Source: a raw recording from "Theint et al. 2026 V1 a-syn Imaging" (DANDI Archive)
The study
Thy1-jRGECO1a mice were injected in primary visual cortex (V1) with alpha-synuclein pre-formed fibrils, which seed aggregates like those of Lewy body dementias, or with a control solution. They were imaged awake through a cranial window over the following months to ask how cortical alpha-synuclein pathology affects spontaneous and visually evoked neuronal activity.

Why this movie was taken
It is one of many recordings in the collection, not chosen for what it shows, and may be uneventful. An awake, head-fixed mouse faces a black screen 6 months after injection; the file does not say which injection it got. Two-photon imaging of upper-layer V1. The red calcium indicator jRGECO1a brightens in neurons and their processes when they fire; aggregates are not reported. Left: fluorescence, fixed contrast. Right: same field, dF/F against each pixel's 30th percentile in the clip, smoothed, black 0% to white +60%; faint flickering grain is photon noise. Pixels 1.1 µm, each panel about 0.41 mm wide. Excerpt of 59.6 s from a longer recording, 150 frames 0.4 s apart, each averaging 4 raw frames (10 Hz). Rigidly aligned; motion in depth remains and bleaching is uncorrected. View may be rotated or mirrored.

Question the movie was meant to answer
Without a visual stimulus, which cells or processes, if any, change in fluorescence, when, where and how strongly?

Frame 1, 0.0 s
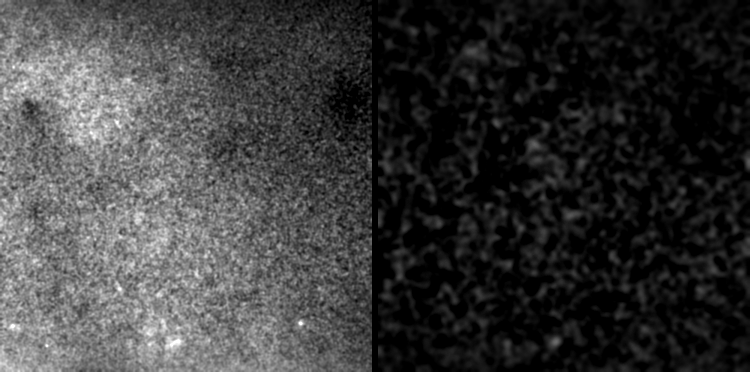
The tissue is upper-layer visual cortex of an awake mouse, where the Thy1 promoter drives jRGECO1a mainly in excitatory pyramidal neurons. When such a neuron fires, voltage-gated channels admit calcium, which binds the sensor's calmodulin domain and brightens it; the signal rises quickly and decays over a fraction of a second to seconds, as pumps and buffers clear the calcium. Synaptic input can also raise calcium locally in dendrites. With only a black screen to face, activity should come mostly from recurrent cortical circuits, thalamic input and arousal or movement. The study asks whether seeded alpha-synuclein, which in other work accumulates at presynaptic terminals and in cell bodies, alters this spontaneous firing; neither aggregates nor the injection type can be read here.

At this moment the network looks quiet. Baseline fluorescence is a diffuse haze, probably densely intermingled dendrites and axons, with few distinct cell bodies. Small bright spots may be processes or cells with high resting signal, or indicator trapped in lysosomes, as reported for jRGECO1a elsewhere. Dim patches are probably shadows of overlying vessels. The dF/F map holds only weak grain, with a slightly stronger spot near the bright cluster that one frame cannot distinguish from noise.

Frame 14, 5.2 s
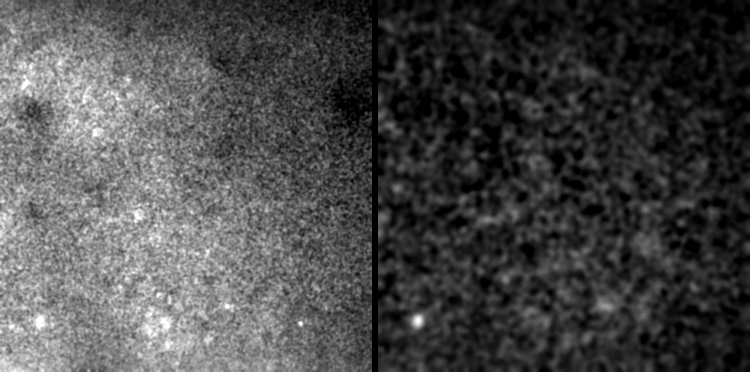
Two compact structures, probably single pyramidal cells or their dendrites, brighten separately, as sparse, unsynchronised spontaneous firing would produce. The first sits below the centre of the field: it flickers up weakly at 0.8 s, is lost in the grain at 1.6 s, climbs again at 2.0 s, nears the top of the dF/F scale (about +60%) at 2.4 s, is dimmer at 2.8 s and is gone by 3.6 s. The second, roughly 0.2 mm away near the lower-left corner, is absent at 4.8 s and similarly bright now. A rise and fall within about a second fits a short burst of spikes opening calcium channels, followed by clearance. At roughly 10 µm across, each could be a small soma or a thick apical dendrite cut crosswise.

The neuropil also brightens in every part of the field, from 1–3% above baseline at 4.8 s to 5–10% now, perhaps from weak shared input to many dendrites and axons. The vessel shadows and the fixed bright spots change no more than photon noise would change them, so no shift in depth is detectable, although a small one cannot be excluded.

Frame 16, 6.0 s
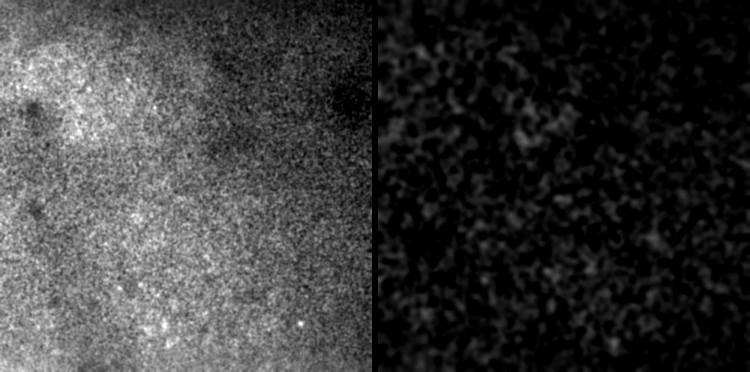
The tissue returns to a quiet baseline, and the second candidate cell loses its signal within one step. That spot, near the lower-left corner, goes from near the top of the dF/F scale at 5.2 s to a faint residue at 5.6 s and to nothing now. In Thy1-jRGECO1a mice the somatic signal in visual cortex halves in only about 110–180 ms after its last response peak, faster than with virally delivered sensor (PMC6181368). Most of a short transient can therefore disappear within 0.4 s, and the loss remains compatible with a brief burst, though one bright frame cannot prove firing.

The diffuse neuropil dims in all regions over the same 0.8 s, from 5–10% to within about 2% of baseline, as calcium clearance after weak shared input would allow. The vessel shadows and fixed bright spots stay the same within noise, so a depth shift is not needed to explain it. A weaker patch in the lower right-central field lasts through 5.6 s and is gone at 6.0 s; it could be brief dendritic calcium.

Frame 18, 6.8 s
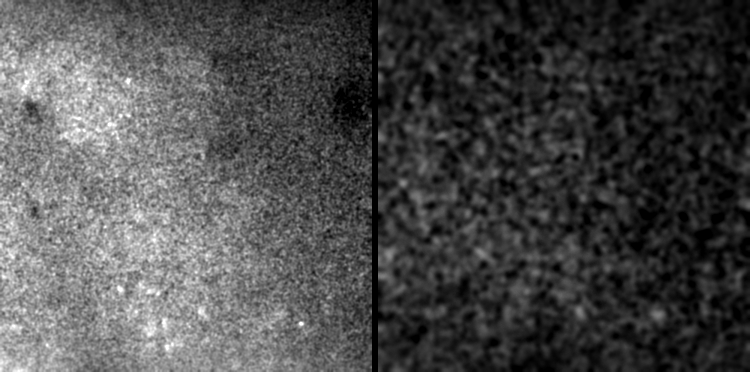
The neuropil brightens almost everywhere at once, which could be a brief wave of shared input to the intermingled dendrites and axons, with no single cell standing out. After dipping slightly further at 6.4 s, dF/F rises within one 0.4 s step to about 6–10% above baseline, far below the +60% ceiling and strongest in the lower-left tissue. Calcium entering many pyramidal dendrites and axons together, as happens during spontaneous network or arousal events in other cortical recordings, could rise this fast.

The fixed bright spots keep their brightness and the vessel shadows keep their contrast through the rise, within photon noise, so the frames give no sign that the tissue moved into a brighter layer. A shift too small to detect remains possible. Two faint compact spots in the lower right-central field barely exceed the grain, so neither counts as a firing cell. A gradual decay over the next second would favour calcium.

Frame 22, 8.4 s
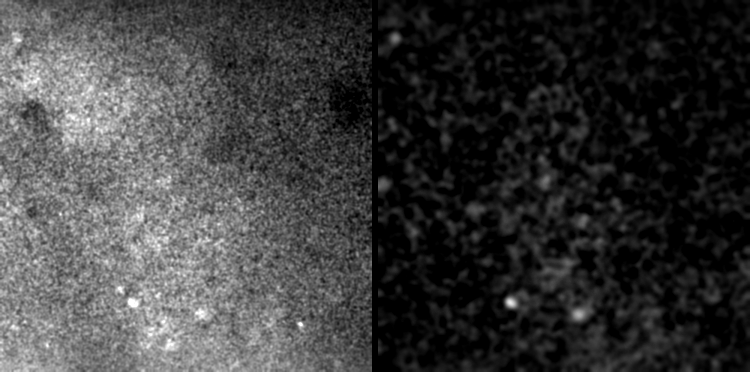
The field-wide rise in the neuropil peaks and fades, and a few compact structures brighten as it ends, consistent with sparse pyramidal firing. Averaged over the field, dF/F peaks at 7.2 s (6–12% by region) and then falls in steps at 7.6, 8.0 and 8.4 s to within a few percent of baseline, fastest in the lower-left tissue. A decline spread over about 1.2 s, with the vessel shadows and fixed bright spots unchanged within noise, suits weakening shared calcium entry better than a jump in depth, although the cause of that input is not visible.

At 8.0 s a structure about 10 µm across in the lower left-central tissue jumps to the +60% ceiling, then dims slightly by 8.4 s. A second, roughly 75 µm away, appears at the same time and holds about half that strength, while a fainter neighbour, already weakly raised at 7.6 s, fades. A small spot near the upper-left corner persists too. These differing time courses lean toward separate calcium transients in cells or dendrites rather than one refocusing.

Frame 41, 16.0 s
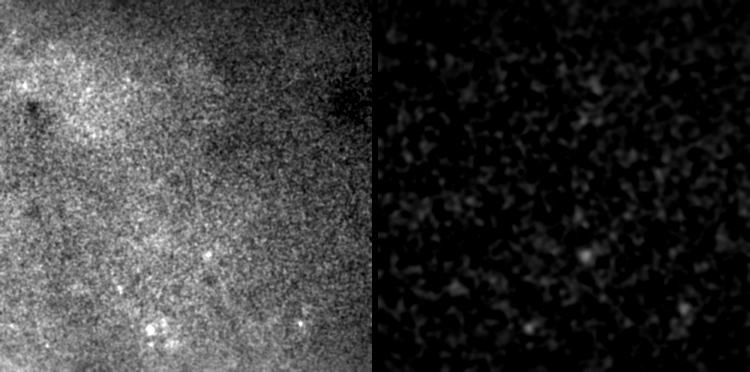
Several single cells or processes give brief calcium signals before the cortex falls quiet, with no sustained or synchronised firing. Of the two structures bright at 8.4 s, the stronger fades step by step through 8.8 s and is gone by 9.6 s, as clearance after a burst would produce; the other is lost by 8.8 s. A site at the upper-left edge then builds from 8.8 s to near the +60% ceiling at 9.2–9.6 s and subsides by 10.8 s, although its position at the border limits what it can show. Just below the field's centre another reaches almost +50% at 10.0 s, holds at 10.4 s and declines through 11.2 s. Such graded fading at a fixed place favours firing of a pyramidal soma or dendrite over a passing change of focus.

The neuropil brightens weakly at 12.0 s, most around the upper-left bright patch, then sinks to the darkest map so far at 14.8 s.

Now the compact site that fired at 2.4 s, below the field's centre, rises again: absent at 14.8 s, faint at 15.6 s and moderate at 16.0 s. The small spot in the lower right keeps a steady brightness, which suggests stable resting fluorescence or trapped indicator rather than spiking.

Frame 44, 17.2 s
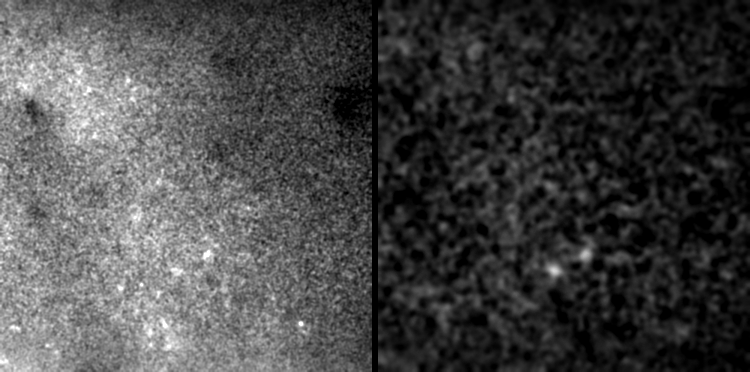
Two neighbouring structures, probably pyramidal somata or thick dendrites about 40 µm apart, brighten together, most simply because both fire briefly. The one below the field's centre did not keep building from 16.0 s: it fades to a diffuse patch at 16.4 s, is lost in the grain at 16.8 s and returns at 17.2 s, its third period of activity in this place. Its partner, toward the lower left, shows no distinct signal until it appears and slightly outshines it, still short of the +60% ceiling; a fainter transient occurred at this same site at 8.0 s.

Two short bursts, the second shared with a connected or co-driven neighbour, could produce this. The fixed bright spots nearby do not dim as the pair appears, so refocusing has no direct support, although one shared frame is too little to show coupling.

The neuropil also brightens weakly but progressively over these 1.2 s, from near baseline to about 4–7% across the field, as gradually building shared input to dendrites and axons would produce.

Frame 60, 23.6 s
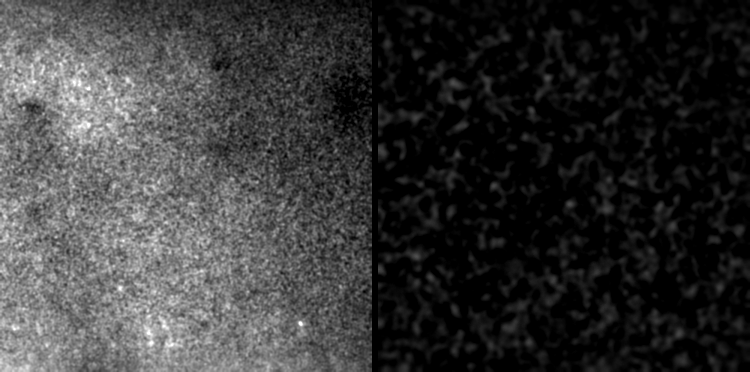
Calcium signals move from site to site and several recur, as a few pyramidal neurons or their dendrites firing in turn would produce, before the field falls quiet. After the 17.2 s pair, a site in the lower central field fires at 17.6 s and fades at 18.0 s, and another near the lower-left corner follows at 18.0 s. Near the lower edge, right of centre, a structure with a bright core about 10 µm wide and a fainter halo, perhaps a soma, rises and falls over 18.4–19.2 s and again over 20.4–21.2 s, reaching the +60% ceiling at 20.8 s, the strongest signal here.

At 20.4 s several spots line up over roughly 0.1 mm below the field's centre. Two of them brighten alone at other times, so they are probably separate cells or branches rather than one dendrite. One, the recurrent site below the centre, stays raised from 20.0 to 21.6 s; the spot seen at 22.0–22.4 s is a different one about 20 µm away.

At 22.0–23.2 s a row of left-side spots, about 25–30 µm apart and extending to roughly 50 µm, lights up and fades gradually, as one dendrite might. Another site about 0.12 mm away holds at about +50% through 22.8 s.

The neuropil is weakly raised around 20.8 s and sinks to baseline by 23.6 s, when all these sites are silent.

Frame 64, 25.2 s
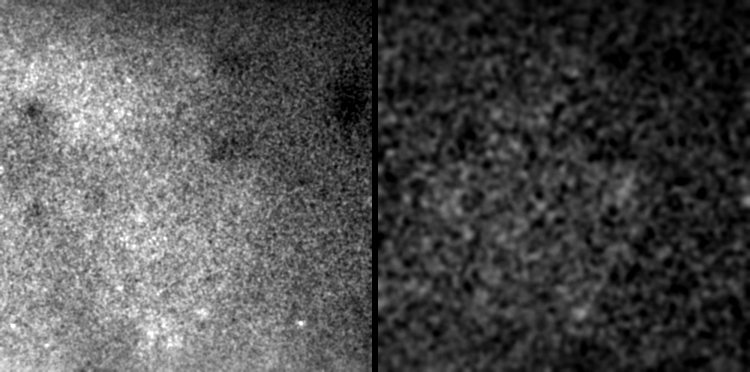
The neuropil recovers from a very dark level and brightens across the whole field, most simply because many intermingled dendrites and axons share a weak wave of calcium entry. dF/F is lowest at 24.0 s, creeps up through 24.8 s, then rises steeply in the last 0.4 s to about 8–12% above baseline, a little more in the central and left tissue, still far below +60%. The vessel shadows and fixed bright spots keep their contrast within noise, so a move to a brighter depth is possible only if it is too small to detect.

A few compact sites, perhaps pyramidal somata or dendrites, brighten modestly in turn. One within the lower-left cluster appears at 24.4 s and then weakens. Another, just right of centre, builds to 24.8 s and is no longer distinct now, while a third appears roughly 45 µm from the first, at the lower central site that fired at 17.6 s. Sparse firing could produce this sequence, but each signal is weak and short, so noise or a slight change of focus could also explain it.

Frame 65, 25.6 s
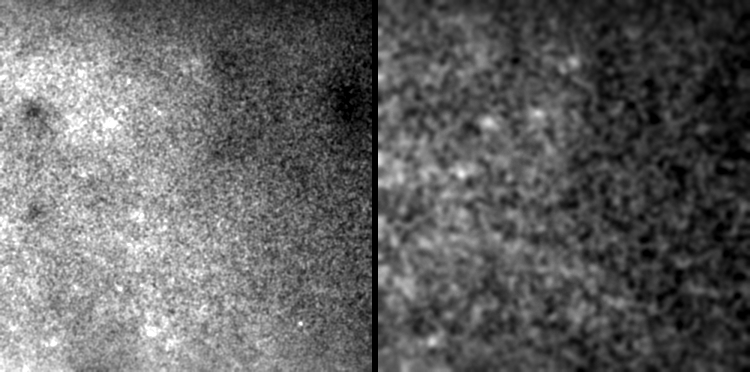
The whole neuropil brightens abruptly, and about twice as much on the left as on the right, as a strong regional wave of calcium entry into intermingled dendrites and axons would produce. Within 0.4 s fluorescence climbs from about 9–12% to 22% above baseline in the left tissue, and from about 8% to 11–12% on the right, where the dF/F map understates it because dim tissue is damped. This is the largest shared rise so far and continues the recovery begun at 24.0 s. The vessel shadows keep their relative darkness and the fixed bright spots lose at most a tenth or so of their brightness, near the noise, so a large shift in depth is not supported; a small one could still add to the rise.

Several compact sites, perhaps pyramidal somata or dendrites, appear together against it: three in the upper-left tissue about 55–60 µm apart, a weaker one nearer the top, and one near the lower-left corner. The lower-central spot is no longer distinct. Co-driven firing within the wave is plausible, but each stands only 20–30% above a bright surround. Outlasting the wave with a gradual decay would favour real transients.

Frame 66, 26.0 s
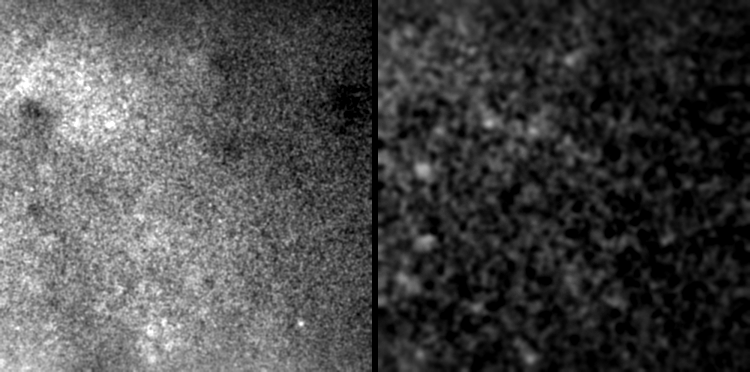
The regional wave in the neuropil is ebbing, as calcium cleared from many dendrites and axons would be expected to do. Over 0.4 s the upper-left tissue falls from 22% to 13% above baseline, the lower left from 22% to 7%, and the right to 2–5%. This incomplete, graded fall fits the fast decay of jRGECO1a in Thy1 mice, and the vessel shadows again show no change beyond noise, so the wave now looks more like activity than movement.

The compact sites behave unevenly. In the upper-left tissue one keeps its place and most of its contrast, its neighbour spreads into a weak patch and the third is lost, as is the spot near the lower-left corner. The site nearer the top persists. The two survivors favour real transients; the sites lost in one step could be shorter bursts or chance grain on a bright background.

Two new structures near the left edge, about 80 µm apart and 15–20 µm across, rise moderately while the surrounding neuropil falls. Their size suits pyramidal somata, and they may have just fired.

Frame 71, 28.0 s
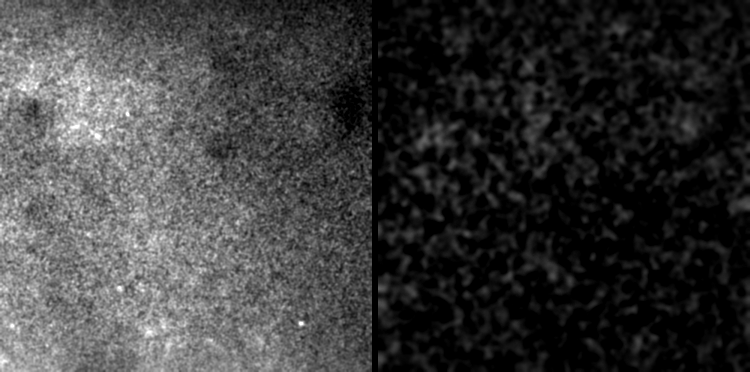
A few cells or processes brighten at scattered places, most consistent with sparse firing of individual pyramidal neurons, before the field goes quiet. The clearest, in the upper-left tissue, jumps to near the +60% ceiling at 26.4 s, is visibly dimmer in the same place at 26.8 s and lost at 27.2 s, a stepwise fade that fits calcium clearance after a short burst. A second site, roughly 35 µm away, follows at 27.2 s and leaves a weaker trace at 27.6 s, while one near the lower-left corner lasts from 26.8 to 27.2 s.

Of the two structures bright at 26.0 s, the upper fades slowly through 26.8 s, favouring a real transient; the lower drops to a trace by 26.4 s, as a shorter burst could. A strong spot appears below the field's centre at 27.6 s and is nearly gone at 28.0 s. It lies about 35 µm from the recurrent site, so it is probably a different cell or branch.

The neuropil keeps a residue of the wave in the upper tissue, about 6% above baseline at 26.4 and 26.8 s, and is near baseline at 28.0 s.

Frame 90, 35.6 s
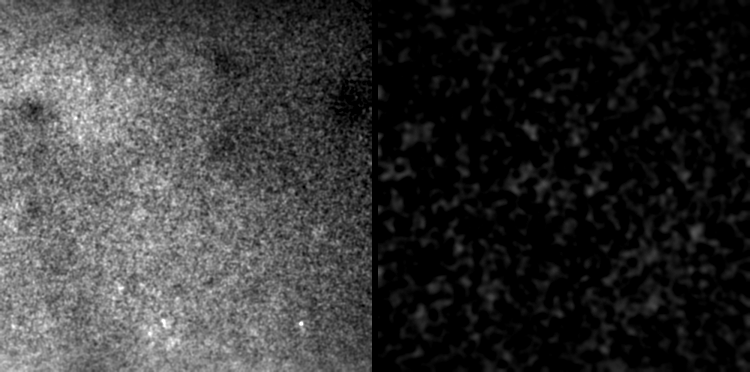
One process near the upper-left edge gives the clearest sign of calcium entering a dendrite or axon, while the rest of the cortex stays sparse and ends quiet. An elongated structure beside a probable vessel is faintly raised at 32.8 s and bright over roughly 50–70 µm at 33.2 s, its outer end highest on the dF/F scale; it is weak at 33.6 s and gone by 34.0 s. That shape suits a pyramidal dendrite lying in the plane, perhaps invaded by back-propagating spikes or driven by local input, and the rise and fall in place favour calcium over a tilt into focus.

Earlier, the site near the lower-left corner that was active at 26.8–27.2 s brightens again at 28.4 s and fades by 29.2 s. At 29.2 s a compact site in the upper-left tissue, faint at 28.8 s, brightens along with weaker ones nearer the centre and in the upper right. The upper-right site was already faintly raised at 27.2–28.0 s, and this recurrence favours a real transient. These signals are lost by 30.4 s.

Faint curved lines right of centre at 32.0 and 34.4 s barely exceed the grain. The neuropil shows no sustained wave and is very dark at the end.

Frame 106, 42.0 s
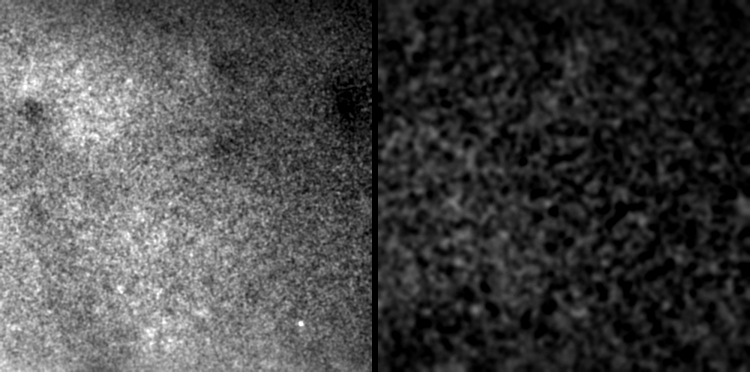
The neuropil stays dark for several seconds and then brightens broadly in one step, while no cell body or process gives a convincing spike-related signal. From 35.6 to 38.8 s, only faint compact sites rise above the grain, the clearest in the left tissue at 36.4 s, one right of centre at 36.8 s and another in the upper-left tissue at 37.6 s, and none lasts at a strong level, so pyramidal firing in this plane is sparse or below detection.

dF/F is lowest at 40.0 s, recovers partly by 40.8 s, mainly in the upper-left tissue, sinks again at 41.2–41.6 s, and at 42.0 s jumps across the whole field to about 5–8% above baseline, strongest in the lower left and far below +60%. The two rises are therefore separate, and the second is faster than 0.4 s. Shared calcium entry into many dendrites and axons could produce it, as in the earlier field-wide episodes. Blood-volume changes usually take longer, and the vessel shadows and fixed bright spots show no change beyond noise, so movement in depth has no direct support here.

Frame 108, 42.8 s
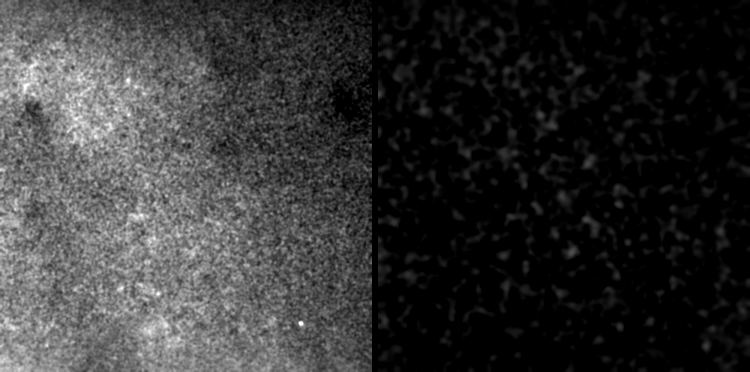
The neuropil loses its broad brightening within 0.8 s and returns to baseline or just below, so any shared calcium entry into these dendrites and axons was weak and short. The fall is uneven: at 42.4 s dF/F has already dropped to 1–3% on the right and in the lower centre while the left and upper-central tissue stays raised at 5–7%, and by 42.8 s only faint scattered grain remains. A decline over two steps is well within the time jRGECO1a needs to clear in Thy1 mice, and the fixed bright spots and vessel shadows show no change beyond noise, so it does not require a return in depth. The lag of the left tissue may mean that input there lasted slightly longer.

No pyramidal soma or process gives a convincing transient. A spot in the left-central tissue is distinct in fluorescence at 42.4 s but barely stands out in dF/F, as a structure with steady resting signal would. A weak site near the lower-right edge also appears at 42.4 s and does not last.

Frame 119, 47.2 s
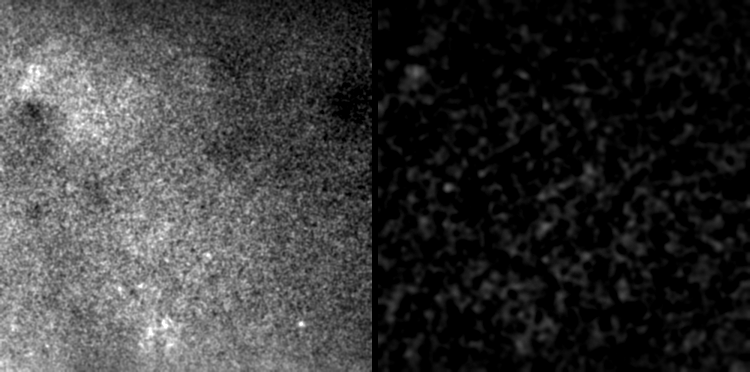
One neuron or process in the bright lower-left cluster gives one of the better-supported calcium transients so far, probably a short burst in a pyramidal soma or thick dendrite, while the rest of the cortex stays sparse. Roughly 10–15 µm across, it is already faintly visible at 43.6 s with little rise in dF/F. It rises modestly at 44.4 s, strengthens in the same place to high on the dF/F scale at 44.8 s, is weak at 45.2 s and lost by 45.6 s, as clearance would allow. Because a faint spot remains there before and after, calcium entry explains this better than a structure merely moving into focus.

Another site about 70 µm away brightens only at 44.4 s, so co-activation is uncertain. In the upper-left tissue a separate site builds over 44.8–45.2 s to about +35% and is nearly gone by 45.6 s, a second small transient as the first ends.

The neuropil rises weakly at 43.6 s in the upper left and at 44.8 s more in the lower tissue, then is very dark by 46.4 s. At 47.2 s a faint patch in the upper-left bright tissue and a small spot below it are too weak to call firing.

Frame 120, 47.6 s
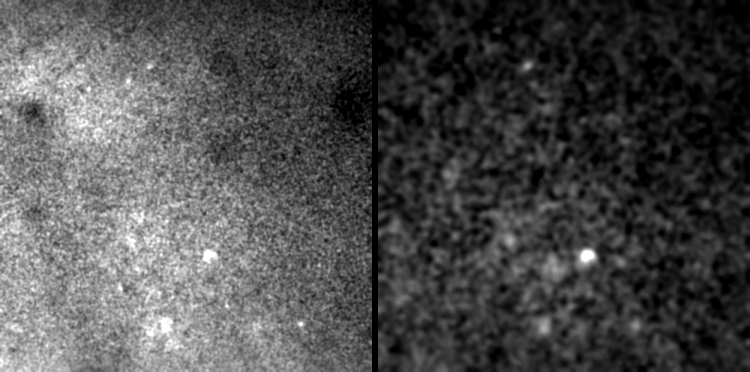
One neuron or thick process below the field's centre probably fires a short burst, letting in enough calcium to take jRGECO1a to the +60% ceiling within about 0.4 s. A smaller, faint spot already sits there in fluorescence at 47.2 s, with dF/F only slightly raised. It is now a bright, compact body about 15 µm across, which suits a small pyramidal soma or a dendrite cut crosswise. A structure visible beforehand favours calcium entry over something newly moved into focus. Strong or moderate signals arose at this same place at 2.4, 16.0, 17.2 and 20.0–21.6 s, so this is probably a repeatedly active neuron; the 27.6 s spot was a different site about 35 µm away.

The neuropil also brightens across most of the field, and most strongly around this cell: about 12–14% above baseline in the lower-left and lower-central tissue against 5–9% elsewhere. Fainter sites appear to the lower left, in the lower-left cluster and near the top. Their shared onset could reflect common input, and the fixed bright spots and vessel shadows show no change beyond noise that would point to a depth shift. A gradual fade in place would support firing.

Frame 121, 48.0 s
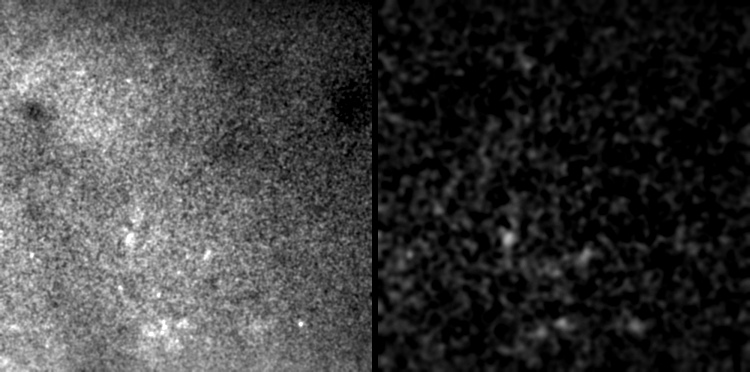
The likely burst below the field's centre is fading in place: its site falls from the +60% ceiling to a bit under half that height in one 0.4 s step, and the round body shrinks to a short tilted streak. Partial loss with a trace in the same place is what pumps and buffers clearing calcium would leave, and it is no faster than this sensor allows in Thy1 mice, where the signal halves in 110–180 ms (PMC6181368). The expectation of a gradual fade is therefore met so far, although a small focus change cannot be excluded.

The neuropil dims almost everywhere, most in the lower tissue where it had risen most, from 12–14% to about 4% above baseline. Against that fall, a site roughly 85–90 µm away, faint at 47.6 s, strengthens in place to a moderate level, perhaps a second soma or dendrite firing slightly later. In the lower-left cluster one spot dims as a neighbour about 20 µm away appears, which is too weak to call firing.

